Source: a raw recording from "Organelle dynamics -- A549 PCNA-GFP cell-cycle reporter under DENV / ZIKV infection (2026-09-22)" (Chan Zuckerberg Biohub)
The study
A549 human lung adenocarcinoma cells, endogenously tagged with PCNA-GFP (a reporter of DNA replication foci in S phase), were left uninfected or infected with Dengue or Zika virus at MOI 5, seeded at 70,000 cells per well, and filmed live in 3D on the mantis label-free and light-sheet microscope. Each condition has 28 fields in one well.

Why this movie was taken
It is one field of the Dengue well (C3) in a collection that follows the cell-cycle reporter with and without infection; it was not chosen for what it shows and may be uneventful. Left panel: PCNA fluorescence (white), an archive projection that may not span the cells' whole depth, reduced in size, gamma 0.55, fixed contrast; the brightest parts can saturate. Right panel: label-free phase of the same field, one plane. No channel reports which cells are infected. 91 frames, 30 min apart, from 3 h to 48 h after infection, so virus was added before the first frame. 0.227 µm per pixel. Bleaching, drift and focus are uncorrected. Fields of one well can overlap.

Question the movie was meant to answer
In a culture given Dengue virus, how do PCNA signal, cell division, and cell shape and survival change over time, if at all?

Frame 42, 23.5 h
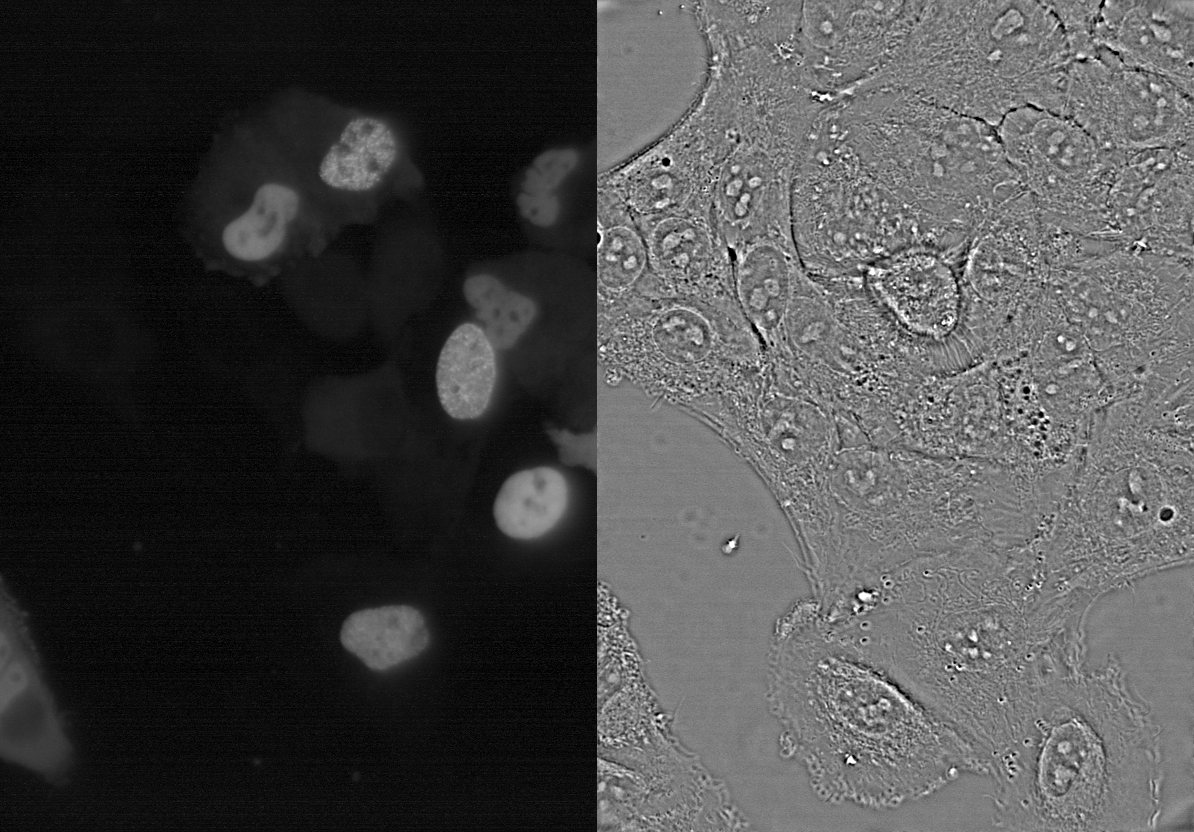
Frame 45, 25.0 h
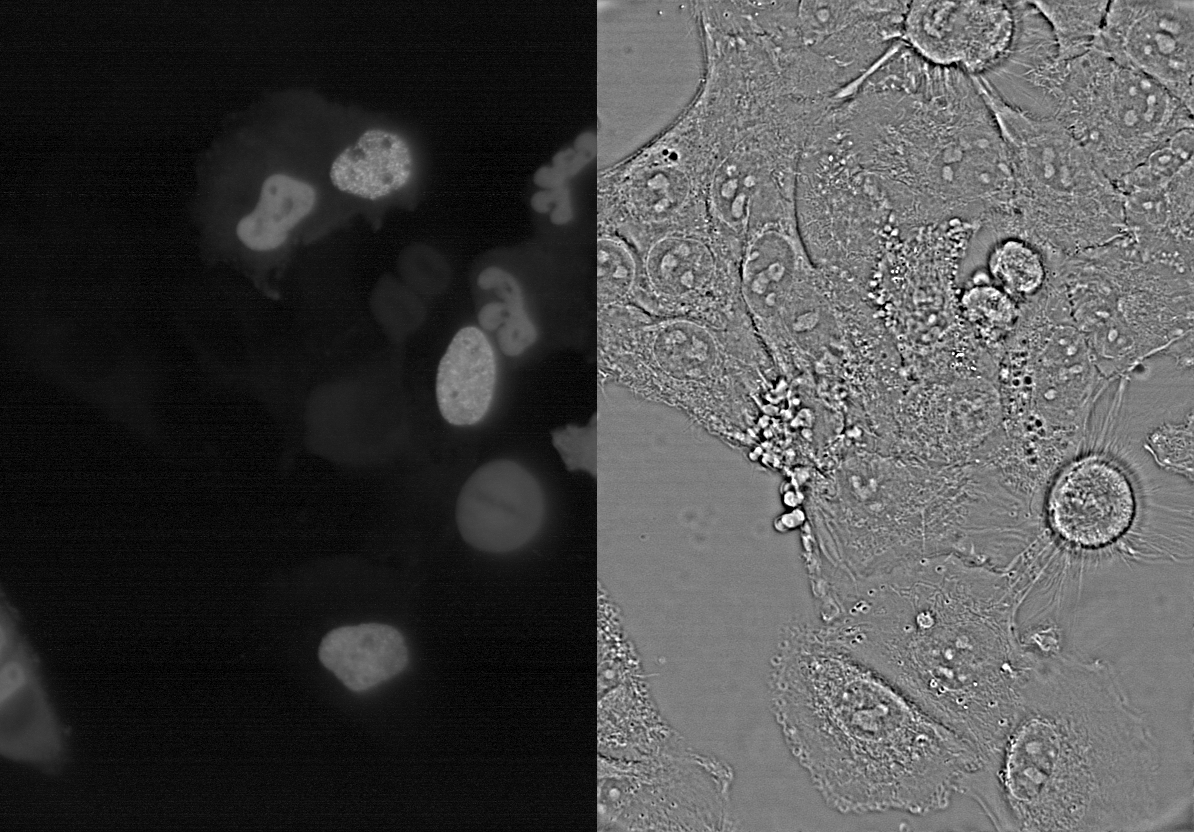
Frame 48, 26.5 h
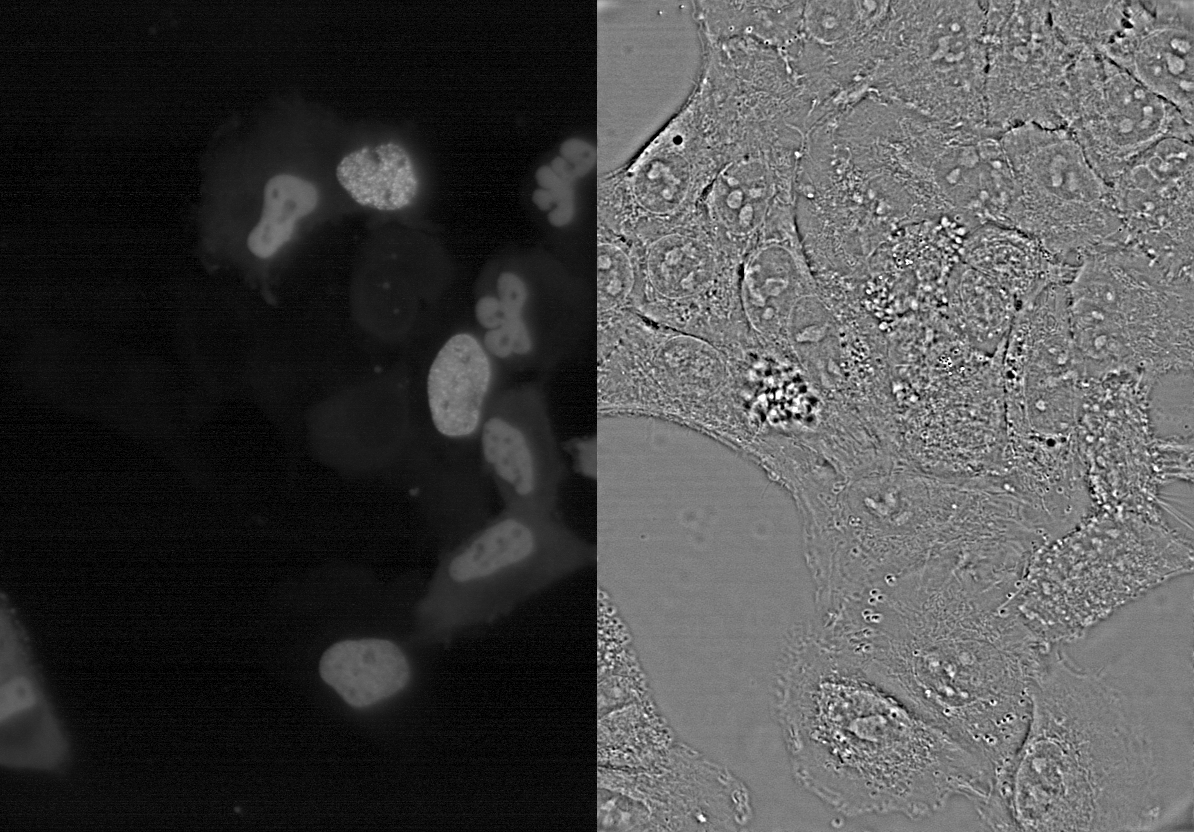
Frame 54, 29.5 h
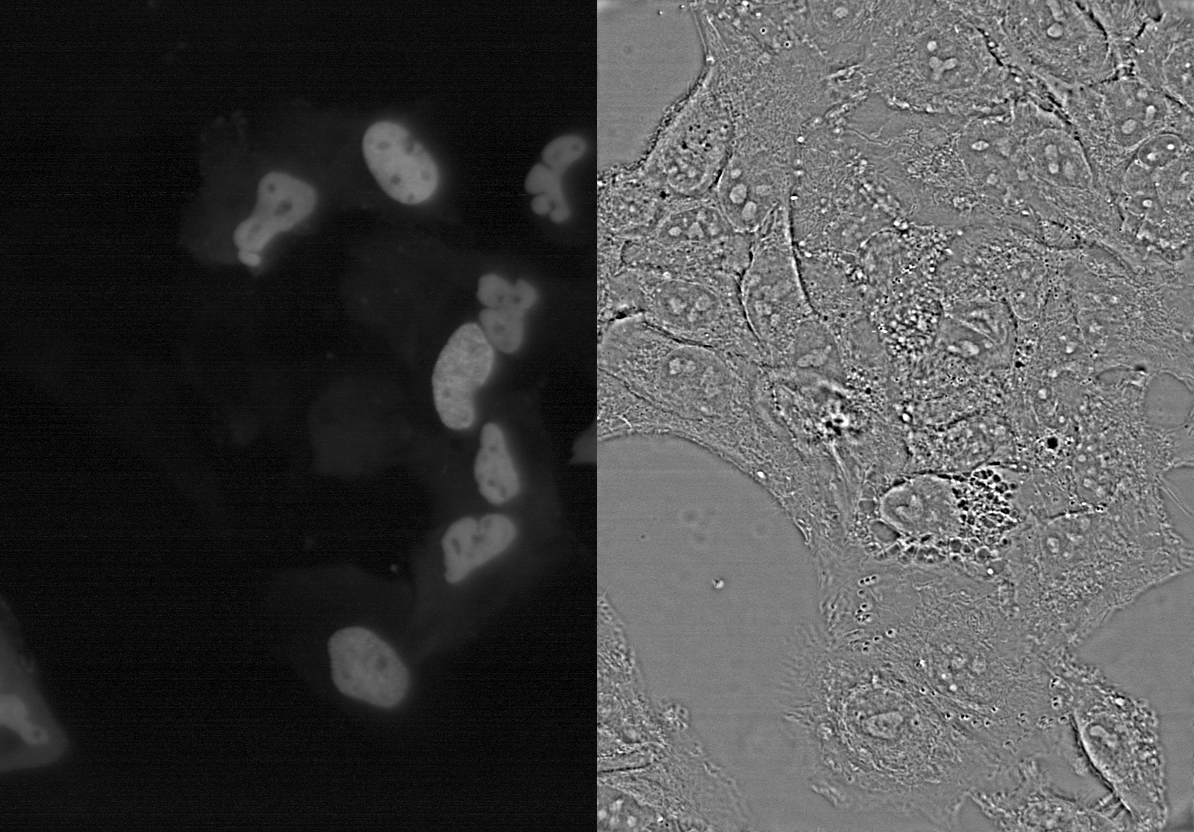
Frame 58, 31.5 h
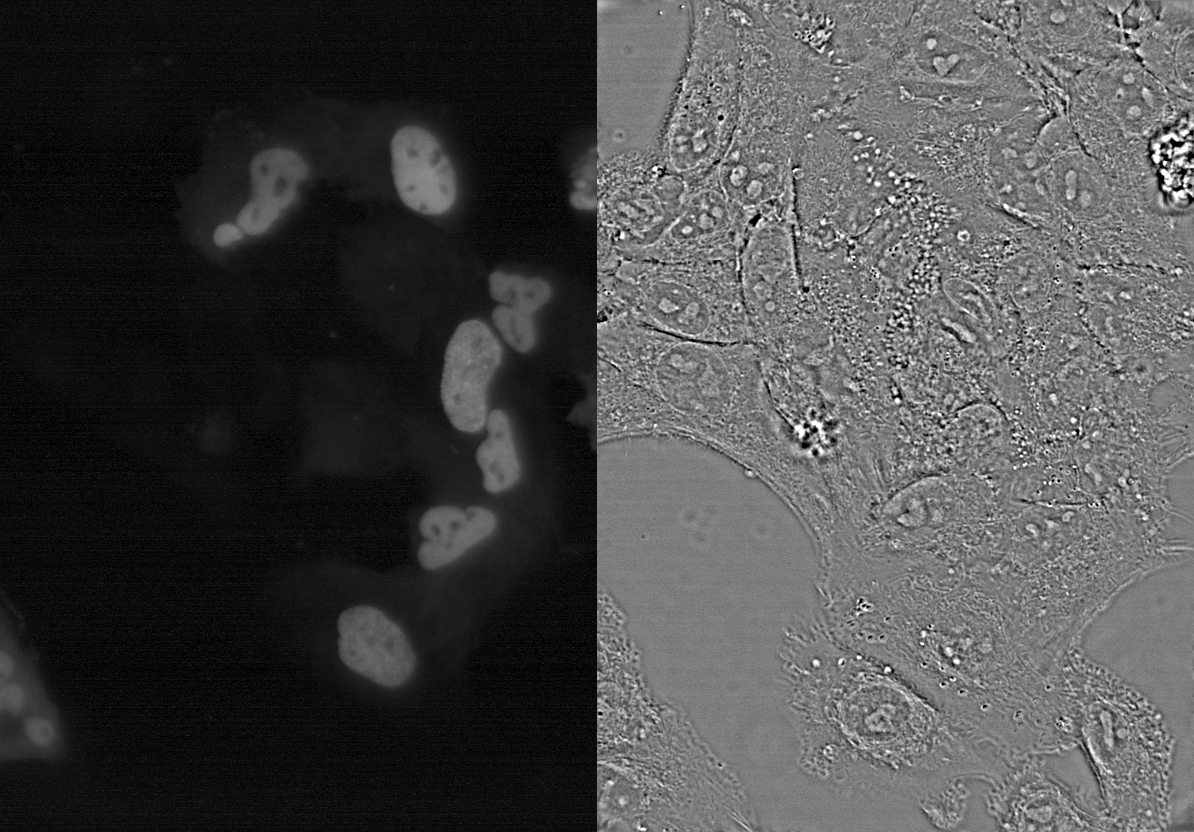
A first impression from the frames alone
One nucleus keeps faint granular PCNA for about a day after its foci fade. Seen: this nucleus enters S at 14 h, loses strong foci by about 23.5 h, then stays finely grained while adjacent nuclei of similar brightness look smooth. The grain is still visible at 34.5, 39.0 and 44.5 h, and the cell neither divides nor dies by 48 h. Her sister fades to almost smooth instead. Inference: PCNA may stay on chromatin at stalled forks or repair sites, or replication may continue very slowly. Textured diffuse PCNA around chromatin is the plain alternative. This is separate from the fading itself because the state persists and is compatible with survival.

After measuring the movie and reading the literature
Some dengue-well nuclei keep grainy PCNA after replication foci fade
In two dengue-well fields, 5 of 8 measured cells that started copying their DNA lost the bright copying spots early and kept a faint grain of the copying protein, without dividing, to the end of filming, while 0 of 8 in two uninfected fields did so; whether copying had really stopped, and whether the virus was the cause, is untested.

Three things are untested: whether replication stopped, whether the remaining PCNA is bound to chromatin, and whether dengue is responsible. They need EdU, FRAP or pre-extraction, and an infection stain. The only related test possible here, whether the grain is stable over 30-60 min, failed to separate grainy from smooth nuclei.

What is seen is a pattern. A cell copying its DNA gathers PCNA into bright foci, and afterwards PCNA becomes smooth. In two uninfected fields all 8 measured S phases did this: 26-38 frames of strong texture (one was already in S and its track had a gap), then smooth within about a frame. In two dengue-well fields, 5 of 8 instead kept a weak grain to the end of the film and did not divide; 3 of 8 turned smooth, and one of those divided. Adding completions seen only by eye makes it 5 of about 14.

The reported nucleus was smooth after its 3 h division, had foci from about 14 to 23 h, then stayed grainy to 48 h. Its grain is about twice that of smooth nuclei at equal brightness (0.045 against 0.021) and exceeds a sharp neighbour in 5 of 5 same-frame patches, though two of these are weak. Its sister is also raised (0.033 against 0.0245), contrary to the first reader, but overlaps the smooth range in places.

In field 0061 one nucleus was smooth for at least 13 h (0.020), then had foci, then stayed grainy (0.040), beside a nucleus smooth throughout. Its two other grainy nuclei were already slightly raised in one early frame. Field 0106 does not show the persistent state: foci were lost or dimmed in two nuclei, but both left the frame and one re-brightened.

Could processing make it? A partial-depth projection could reveal more texture as nuclei flatten, but nuclei of similar area stayed smooth; size reduction and compression should blur grain. All 91 frames were used.

The best reading is a slowed or incomplete S phase with residual PCNA. The nearest work opened is PMC11765805: hydroxyurea-stalled forks lose most PCNA and keep a slow residue, over an hour. A grain lasting about a day in dengue-well cells is what remains new. Histone shortage under stress (PMC7366693) is a possible route only.

Limits: one well per condition, no infection marker, unblinded selection, and five nuclei from about three cells or sister pairs (about 3 of 6 units against 0 of 7, roughly p = 0.07). The 28 fields per well would allow a proper count.

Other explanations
1. Diffuse PCNA textured by chromatin (about 30%). For: residual grain is weak; G1 and G2 nuclei also have reproducible texture; 30-min pattern correlation did not separate P1 (0.43), B (0.52) from smooth N (0.51), T (0.52), G2 (0.51). P2 (0.63) and P3 (0.74) were higher, but P3 has a few bright spots. Against: all 5 grainy nuclei had foci first, while nuclei without foci in the same fields stay smooth.

2. Very slow but continuing replication (about 25%, overlaps with the best reading). For: P2 and P3 later gain bright spots and P3's texture rises again. Needs EdU.

3. PCNA at repair sites after S phase or in G2 (about 15%). For: the same spots, enlarged nuclei. Against: no late-S pattern seen before the grain.

4. Noise, bleaching, compression, focus or projection (about 5%). A partial-depth projection could show more texture as a nucleus flattens, and A enlarges from about 3,300 to 5,000 px. Against: T reaches similar area (4,700 px) and N is large, and both stay smooth; same-frame neighbours are sharp. Size reduction and compression should blur grain, not single out nuclei.

5. Well, phototoxicity or clone effect instead of dengue (about 40%). For: one well per condition, few cells, 3 of 8 measured dengue-well S phases end normally smooth. Against: 0 of 8 uninfected under the same imaging.

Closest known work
Nearest opened: PMC11765805 (selected passages), live PCNA at hydroxyurea-stalled forks. Same: foci dissolve and a residue stays (about 18% of PCNA per fork in the largest foci), exchanging slowly. Differs: drug, 1 h stall, foci go within 5 min, cells recover. Left as new: a grain lasting up to about a day or more in 5 dengue-well nuclei that do not divide.

PMC7366693 (selected passages): the integrated stress response, named as virus-triggerable, blocks histone synthesis and slows forks; it cites delayed PCNA removal as a proposed mechanism. Differs: U2OS, no flavivirus, no live PCNA pattern in the passages read.

PMC9937006 (search opening only): coronavirus IBV S-phase arrest and damage response through polymerase delta. Same: RNA virus and S arrest. Differs: other virus, no live PCNA stated.

PMC9606669 (not opened): Zika induces double-strand breaks in neural progenitors; DNA-PKcs restricts Zika in epithelial cells.

PMC5133962 (not opened): Zika p53 activation and cell-cycle arrest in neural progenitors.

PMC12279179 (not opened): states that flavivirus infection almost completely represses host translation; relevant only to the proposed cause.

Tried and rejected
Fading as a distinguishing mark: rejected, smooth nuclei dim too. Frame-to-frame persistence of grain as evidence of binding: not supported, smooth nuclei score alike. 'Sister becomes almost smooth': rejected, though she is near the limit. A simple clock (late entry arrests, early completes): not clean, since P3 enters at frame 12 and stays grainy, R enters at about 16 and finishes, and T enters at about 33 and turns smooth. First segmentation split and merged nuclei, one run died without output, and tracking lost A at frames 32-44 and C1 at about 20-31; A was reseeded, overlaid and given hand patches. Field 0106 was judged by eye only. No tool calls remained for this revision; only wording, counts and probabilities changed.

